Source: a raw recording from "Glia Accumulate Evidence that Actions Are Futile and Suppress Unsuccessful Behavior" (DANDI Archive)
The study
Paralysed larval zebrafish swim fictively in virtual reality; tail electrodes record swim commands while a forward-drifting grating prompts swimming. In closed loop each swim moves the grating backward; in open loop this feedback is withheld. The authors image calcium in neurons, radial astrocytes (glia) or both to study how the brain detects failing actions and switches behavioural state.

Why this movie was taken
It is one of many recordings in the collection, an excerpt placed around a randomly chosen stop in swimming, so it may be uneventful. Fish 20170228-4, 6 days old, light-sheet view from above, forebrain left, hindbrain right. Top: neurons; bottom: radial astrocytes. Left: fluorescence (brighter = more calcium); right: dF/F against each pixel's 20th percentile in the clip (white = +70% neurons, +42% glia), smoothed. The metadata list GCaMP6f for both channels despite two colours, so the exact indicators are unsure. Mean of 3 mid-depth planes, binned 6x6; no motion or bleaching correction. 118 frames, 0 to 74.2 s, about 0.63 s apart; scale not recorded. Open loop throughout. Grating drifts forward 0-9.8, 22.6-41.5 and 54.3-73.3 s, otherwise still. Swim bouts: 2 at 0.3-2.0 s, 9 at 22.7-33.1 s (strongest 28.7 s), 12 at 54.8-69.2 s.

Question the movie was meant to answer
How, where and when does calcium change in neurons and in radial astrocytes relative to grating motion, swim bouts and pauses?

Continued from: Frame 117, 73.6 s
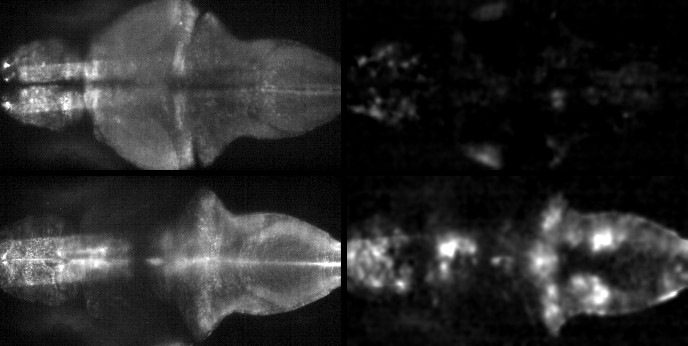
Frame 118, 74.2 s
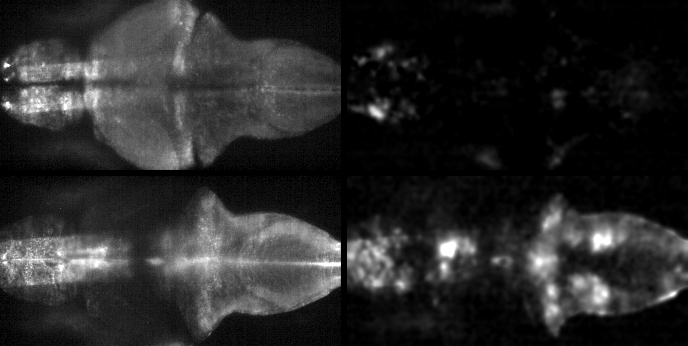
The tectum loses its visual drive as the grating stops, while the radial astrocytes keep the calcium built up during the failed swimming. Both lateral tectal patches fade markedly between 73.6 and 74.2 s, within a second of drift offset. This third offset response again ties their activity to visual motion, with the remaining glow probably indicator decay. No one-sided tectal burst follows yet, but the clip ends too soon to exclude one.

The glial corners, flanks and midline patches barely change in the same interval, so glial calcium does not follow the stimulus from moment to moment. The forebrain-midbrain border patch holds or gains slightly, and the spot ahead of the hindbrain persists as a small ring, perhaps around the ventricle.

A forebrain neuronal cluster flares mainly on one side, probably spontaneously, without matching glial brightening, again arguing against strong crosstalk there. The clip ends before the glia clear, so a third recovery time, and whether swimming could resume, remain untested.

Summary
Forward drift drives visual neurons, which recruit hindbrain circuits to swim and hold position. In open loop every swim fails. In related work, noradrenergic neurons signal failure, radial astrocytes raise calcium after a delay, and glial ATP and adenosine then suppress swimming (PMC12265949).

Here, drift and swimming activated the tectum, cerebellar-region cells and caudal hindbrain tracts in three rounds. The clip opens partway through the first: tracts and lateral glia are already elevated at 0.0 s, before the first listed bout. Glial corners then rose until 5.7 s and cleared by about 20 s. In the second round (bouts 22.7-33.1 s), glia lagged by about 6-7 s, were at about two-thirds of their peak when swimming stopped, peaked 4-5 s later, and cleared by about 51 s. In the third (bouts 54.8-69.2 s), glia rose from 60-62 s, while swimming resumed at 66.0 s despite high glial calcium. They spread to midline and forebrain patches and stayed high at 74.2 s. After each series the fish stayed passive for 4-8 s of continuing drift as motor neurons went quiet.

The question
The movie answers this partly. Timing and place are fairly clear. Lateral tectal neurons follow drift (fading at 11.4, 43.1 and 74.2 s) but drop to about 40-60% of their level once swimming ends. Central tectum, cerebellar-region cells and caudal tracts better follow swimming (26.0 s, versus dimming in a pause at 63.4 s). Anterior hindbrain glia are dark early in swimming (26.0 s), rise after seconds (63.4 s), outlast it (74.2 s), and are nearly reset after the still period (52.6 s). Their corners halve about 11 s after the last bout in both rounds that could be followed.

Cause is not answered. Bouts and drift start almost together, there is no closed-loop comparison, no noradrenergic cell is identified, and swimming continued at 66-69 s with high glia. The weaker tectal response in passivity fits reported state-dependent loss of visual responses (PMC12889612), but loss of swim-related input would look the same.

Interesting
1. Hindbrain glia may carry a fast signal as well as the slow one. Caudal paramedian streaks in the glial channel rise and dip with the swim tracts in the same frames (26.0 s), at about 0.4 of the neuronal change against less than 0.1 in the tectum. A second two-colour fish shows a similar contrast, and a fish with only the glial indicator shows the same streaks at its bouts, so crosstalk is not the explanation. Some swim neurons sharing the label, or tissue movement, remain possible. Confidence is high against crosstalk, moderate that the cells are glia. Test with sparse glial labelling and a calcium-insensitive reference dye.

2. Midline and forebrain-midbrain border glia rise late in all three rounds and clear last in the two that can be followed (21.6 s, 52.6 s; rise at 74.2 s). A second open-loop fish also shows border glia lagging the lateral hindbrain by about 3-5 s. This could mean calcium spreads between glia, or that regional receptors and stores differ. Confidence is good for the border timing, low for the mechanism. Test with faster volumetric imaging, gap-junction block and local noradrenaline uncaging.

3. Compact hotspots appear among glia on one flank and in the forebrain, before or early in the wider rise (61.5-63.4 s). They may be initiation sites or simply sensitive cells. Confidence is moderate that they are glial, low that they initiate anything. Test by single-cell imaging over many trials, then ablating or optogenetically activating those cells.

